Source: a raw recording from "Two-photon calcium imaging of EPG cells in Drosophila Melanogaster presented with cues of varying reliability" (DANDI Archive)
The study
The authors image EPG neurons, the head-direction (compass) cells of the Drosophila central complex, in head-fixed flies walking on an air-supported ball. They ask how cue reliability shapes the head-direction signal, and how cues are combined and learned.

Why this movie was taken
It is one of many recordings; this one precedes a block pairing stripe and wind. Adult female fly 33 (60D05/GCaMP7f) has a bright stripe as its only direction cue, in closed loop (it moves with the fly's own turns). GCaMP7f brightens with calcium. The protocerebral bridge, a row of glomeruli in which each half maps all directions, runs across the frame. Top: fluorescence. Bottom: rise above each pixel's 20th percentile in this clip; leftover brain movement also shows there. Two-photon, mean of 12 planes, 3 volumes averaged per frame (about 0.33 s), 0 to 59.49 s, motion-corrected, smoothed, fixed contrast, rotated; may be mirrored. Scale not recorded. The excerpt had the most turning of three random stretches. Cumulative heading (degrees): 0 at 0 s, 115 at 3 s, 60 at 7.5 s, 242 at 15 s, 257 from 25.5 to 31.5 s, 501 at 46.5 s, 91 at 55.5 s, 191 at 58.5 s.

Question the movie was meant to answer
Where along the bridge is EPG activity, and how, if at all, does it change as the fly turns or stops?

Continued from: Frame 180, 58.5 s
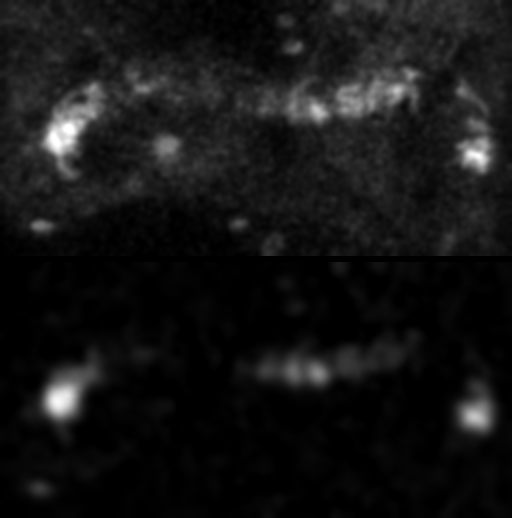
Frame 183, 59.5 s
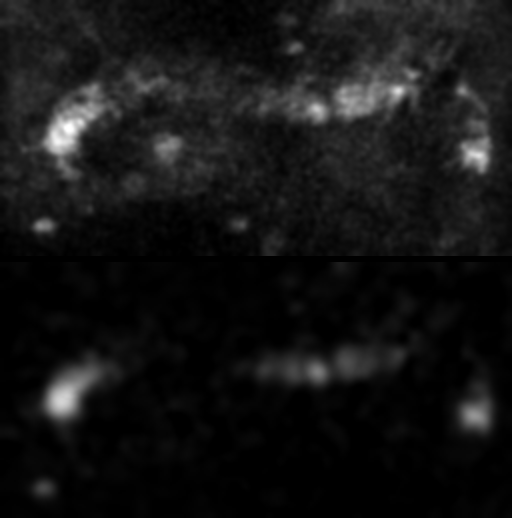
The EPG bump stops advancing across the seam and eases back slightly in the falling-heading direction. By 58.8 s calcium in the limb spreads back toward the midline, and the opposite half's inner glomeruli partly refill. The patches just across the midline dim, and that half's outer end weakens over the second. Both copies shift the same way by less than their own width, and mostly early. From 59.2 to 59.5 s the peaks nearly hold while dimming modestly.

This resembles the rocking across the seam at 16 to 22 s. A small counter-turn is probable, with a stripe-driven correction of an overshoot as the alternative; no heading is given after 58.5 s. The dimming may mean weaker movement drive, as in the quiet hold, but it is too brief to show she has stopped.

The bump therefore ends still straddling the seam, active at both outer ends and around the midline.

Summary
EPG neurons encode heading as one activity bump on the ellipsoid-body ring, copied into each bridge half. Here GCaMP7f calcium mostly formed two copies that moved together, wrapping between outer ends and midline. The bump began at this seam (0 s), moved to the limb and the opposite inner glomeruli (2 to 3.9 s), and returned to the seam by 14.7 s. It rocked there until about 23 s in step with left-right turns, then largely held and dimmed by half while heading stayed at 257 degrees. Activity recovered at 33.0 s; the bump then shifted quickly (33.7, 36.6 s) and moved to the limb-and-inner pair, reaching its furthest point near 501 degrees (46.5 s). It trailed the 410-degree fall, reached the middle and outer end by 53.6 s, was back at the limb pair by 55.2 s, and crossed the seam again by 58.5 s. Self-motion input and the moving stripe probably drove these shifts, with recurrent excitation and inhibition keeping the bump compact.

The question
Largely answered. EPG activity usually occupies one restricted zone in each bridge half: limb plus opposite inner glomeruli (43.8 s), middle plus opposite outer end (53.6 s), or both outer ends plus midline when the bump straddles the seam (0, 22.2, 59.5 s). Both zones shift the same way when heading changes, reverse when it reverses (rocking at 18 to 23 s), and hold but dim while heading is constant (25.5 to 31.5 s). Tracking is imperfect: the bump ignored return turns of about 50 degrees (3 to 4.5 s, 39 to 42 s), lagged at 34.5 to 36 s and after 46.5 s, and by 54 s had covered about half of a 248-degree turn. Several abrupt shifts (2.0, 36.6, 55.2 s) passed through mixed patterns, and the path at 2.0 and 54.6 to 55.2 s is unresolved. Stripe and self-motion contributions cannot be separated here.

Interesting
First, a small spot below the limb brightens when the bump is at or near the seam (14.7, 22.2, 59.5 s) but not at 43.8 or 53.6 s; its signal follows the glomeruli just across the midline most closely (correlation near 0.87). It may be a cell body or neurite of an EPG neuron tuned to that direction. Tuning is fairly sure, identity unsure. Label single cells to test it.

Second, the bump-to-heading offset is not constant. It changes by well over 100 degrees at the first shift (2 to 4.5 s), relaxes over the next ten seconds, stays steady from 24 to 31.5 s, and is far off again near 54 s before coming back. The stripe may re-anchor a bump that self-motion input moves with imperfect gain. The offset changes are fairly sure, the cause is not; compare stripe-off trials at full heading resolution.

Third, calcium dims during constant heading and recovers largely in place at 33.0 s, before the shift at 33.7 s. Other recordings of this dataset also fade when heading stays constant, and EPG bump intensity rises with turning speed in other flies (PMC5440168). Movement state may set bump amplitude separately from position. The sequence is fairly sure, the cause is not; align amplitude to forward and turning speed across many stops.

